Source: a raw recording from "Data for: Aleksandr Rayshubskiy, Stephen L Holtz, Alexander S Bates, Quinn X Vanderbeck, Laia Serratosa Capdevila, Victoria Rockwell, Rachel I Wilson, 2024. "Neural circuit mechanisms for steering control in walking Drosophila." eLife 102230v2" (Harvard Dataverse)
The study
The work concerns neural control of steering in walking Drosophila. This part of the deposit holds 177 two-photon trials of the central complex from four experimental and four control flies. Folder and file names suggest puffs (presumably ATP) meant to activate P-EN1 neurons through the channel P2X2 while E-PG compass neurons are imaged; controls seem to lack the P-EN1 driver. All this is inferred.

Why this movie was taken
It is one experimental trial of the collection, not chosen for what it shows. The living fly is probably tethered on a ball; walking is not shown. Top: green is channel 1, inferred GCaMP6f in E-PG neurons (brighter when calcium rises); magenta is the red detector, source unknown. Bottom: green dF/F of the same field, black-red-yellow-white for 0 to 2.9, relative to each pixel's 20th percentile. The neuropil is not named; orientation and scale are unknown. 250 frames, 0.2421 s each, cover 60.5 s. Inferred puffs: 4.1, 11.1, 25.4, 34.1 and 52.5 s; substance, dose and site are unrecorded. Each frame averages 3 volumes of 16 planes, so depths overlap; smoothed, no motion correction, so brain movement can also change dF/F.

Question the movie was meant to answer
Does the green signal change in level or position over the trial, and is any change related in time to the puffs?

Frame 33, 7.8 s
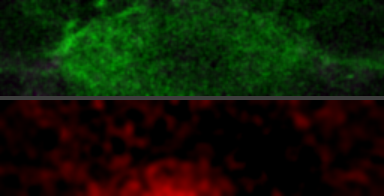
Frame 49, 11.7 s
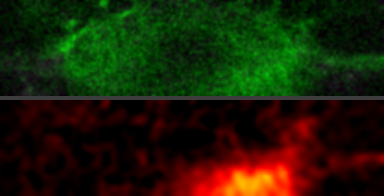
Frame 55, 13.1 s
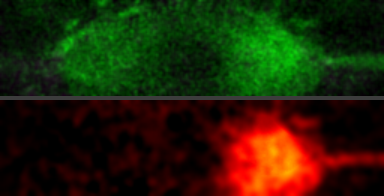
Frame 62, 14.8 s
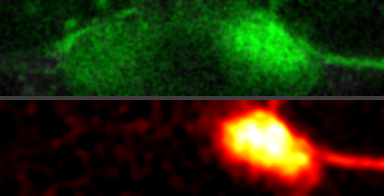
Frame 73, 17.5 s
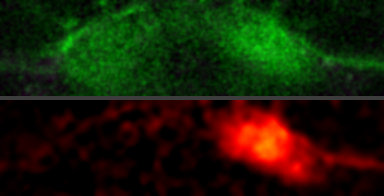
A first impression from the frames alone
Puffs draw E-PG activity to one fixed sector from three different starting places. Seen: the same border sector rises about 0.3 s after every inferred puff. Activity before the puff was weak near the middle of the lower border (first puff), in the opposite flank (third) or in the mid-flank of the same side (fifth); flank and border were near baseline before the second and fourth. Established: P-EN1 cells project with an angular offset and are usually thought to rotate the bump relative to where it is. Inference: strong local drive to a fixed P-EN1 subset acts as an attractor to a place, so displacement direction should depend on starting position. The controls in the summary favour P-EN1 drive over a puff artefact, but genotypes and puff times are inferred.

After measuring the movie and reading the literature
ATP puffs reset fly compass to one place
In 17 of 18 puffs in three flies, the compass signal landed within 30 degrees of one place on the ring, wherever it had been before, and the authors already mention this tendency in their Methods.

E-PG neurons carry the fly's sense of heading as one bump of activity on a ring; P-EN1 neurons normally turn it. The first reader saw puffs pull the bump to one place rather than turning it by a fixed angle. The pixels agree, in the trials I could open.

In this movie the lower-right sector rises after 5 of 5 puffs, within about 0.3 s. The mean rise, 1.87 dF/F, exceeds all 5000 random-time draws. The starting states are less clean than reported: only the fifth puff met a strong bump; the third met weak lower-left activity, the second 0.73 at the lower border.

Across four movies from three flies the sector rises after 18 of 18 puffs, and 17 of 18 landings lie within 30 degrees of one angle; the exception, in fly 17, is near 259. Starts are scattered. Of eight strong starts more than 60 degrees away, 8 land within 30 degrees, in both directions of displacement. Within flies, displacement is no more consistent than after shuffling landings (p=0.117), though slightly above the shuffle mean. The slope of displacement on start is -0.94 for the nine strongest starts, but -0.56 for all 18 and -0.15 in fly 17, so an exact fixed-place law is not shown. One control movie gives 0 of 10.

Could processing have made this? Omitting motion correction changes nothing, and three of four shifts of the ring centre leave the counts unchanged; the fourth was invalid. Averaging three volumes and 16 planes blurs depth and time, so it may blend a fast sweep into an apparent jump, and the lower arc is cut by the frame edge, so angles are approximate. Neither explains a puff-locked rise in one sector that is absent in the control. The red detector moves by up to 2 SD at some puffs, unexplained.

Seen: the landing place and its repeat. Inferred: that a fixed set of P-EN1 cells near the pipette excites this sector and wins against the old bump. Untested: moved pipettes, other trials, other control flies, jump versus sweep.

The source paper already says this. Its Methods place the pipette in the bridge near glomerulus 4 and state that the bump 'tended to jump to the same location in every trial', used to time puffs for large jumps. Local stimulation relocating the bump is also known for compass cells, as described in PMC9286743. Only the small count and slope test are left. The finding is real, largely well read, and not new.

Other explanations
1. Fixed-angle rotation from the start: against, because displacements go both ways and within-fly displacement R is no better than shuffled (p=0.117), while landing R is 0.95. n per fly is 10, 4, 4. Likelihood about 0.04 as the whole account.
2. Puff motion or non-specific ATP effect on E-PG: against, because uncorrected data give the same result, shifts are at most 2.3 px, and the control shows 0 of 10. Not in its favour but to be noted: the red detector rises by 1 to 2 of its own SD after several puffs (2 of 5 in fly 22 t05, 4 of 4 in fly 17, 1 of 4 in fly 23) and falls by 1.4 and 1.8 SD after two fly-23 puffs; this could be bleed-through or dye. One control movie from one fly only. Likelihood 0.04.
3. Coincidence with spontaneous wandering: random-time p of 0.0002 or less in each of four movies. Likelihood below 0.01.
4. A second bump added while the old one fades, or a fast sweep: old and new sectors overlap for 1-2 frames or more (main 52.5 s, fly 17 32.7 s). 0.24 s frames and GCaMP decay cannot separate these; variants of the best explanation.

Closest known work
Nearest, opened: PMC12279373, the same experiment, which states that the bump tended to jump to the same location in every trial. Left as new: only the counts and slope test on 18 puffs.
PMC9286743 (opened, passages): model reproducing Kim et al. 2017, where local optogenetic stimulation makes the bump jump to the stimulated place; same local reset, but head-direction cells are stimulated rather than P-EN1.
PMC10881397 (opened, passages): P2X2 and ATP in the bridge, but in PFL2 cells.
PMC10881393 (opened, passages): focal stimulation of FC2 goal neurons, not the compass.
PMC5440168 (search abstract only): P-EN as the rotation mechanism.
Green et al. 2019 is cited by the source for P-EN1-evoked jumps; my guessed ids for it and for Green et al. 2017 did not return them, so they are leads only.

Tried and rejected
Puff-locked motion (at most 2.3 px, same result uncorrected). Saturation, repeated frames. Random-time null. Fixed rotation. Driver-less control (0 of 10). Ring-centre sensitivity: three shifts unchanged, one invalid. A check stopped on an indexing error; completed for the other movies in a check. Guessed ids for Green 2017 and 2019 failed. Searches found no closer open result. Not run: the other trials and a moved pipette.

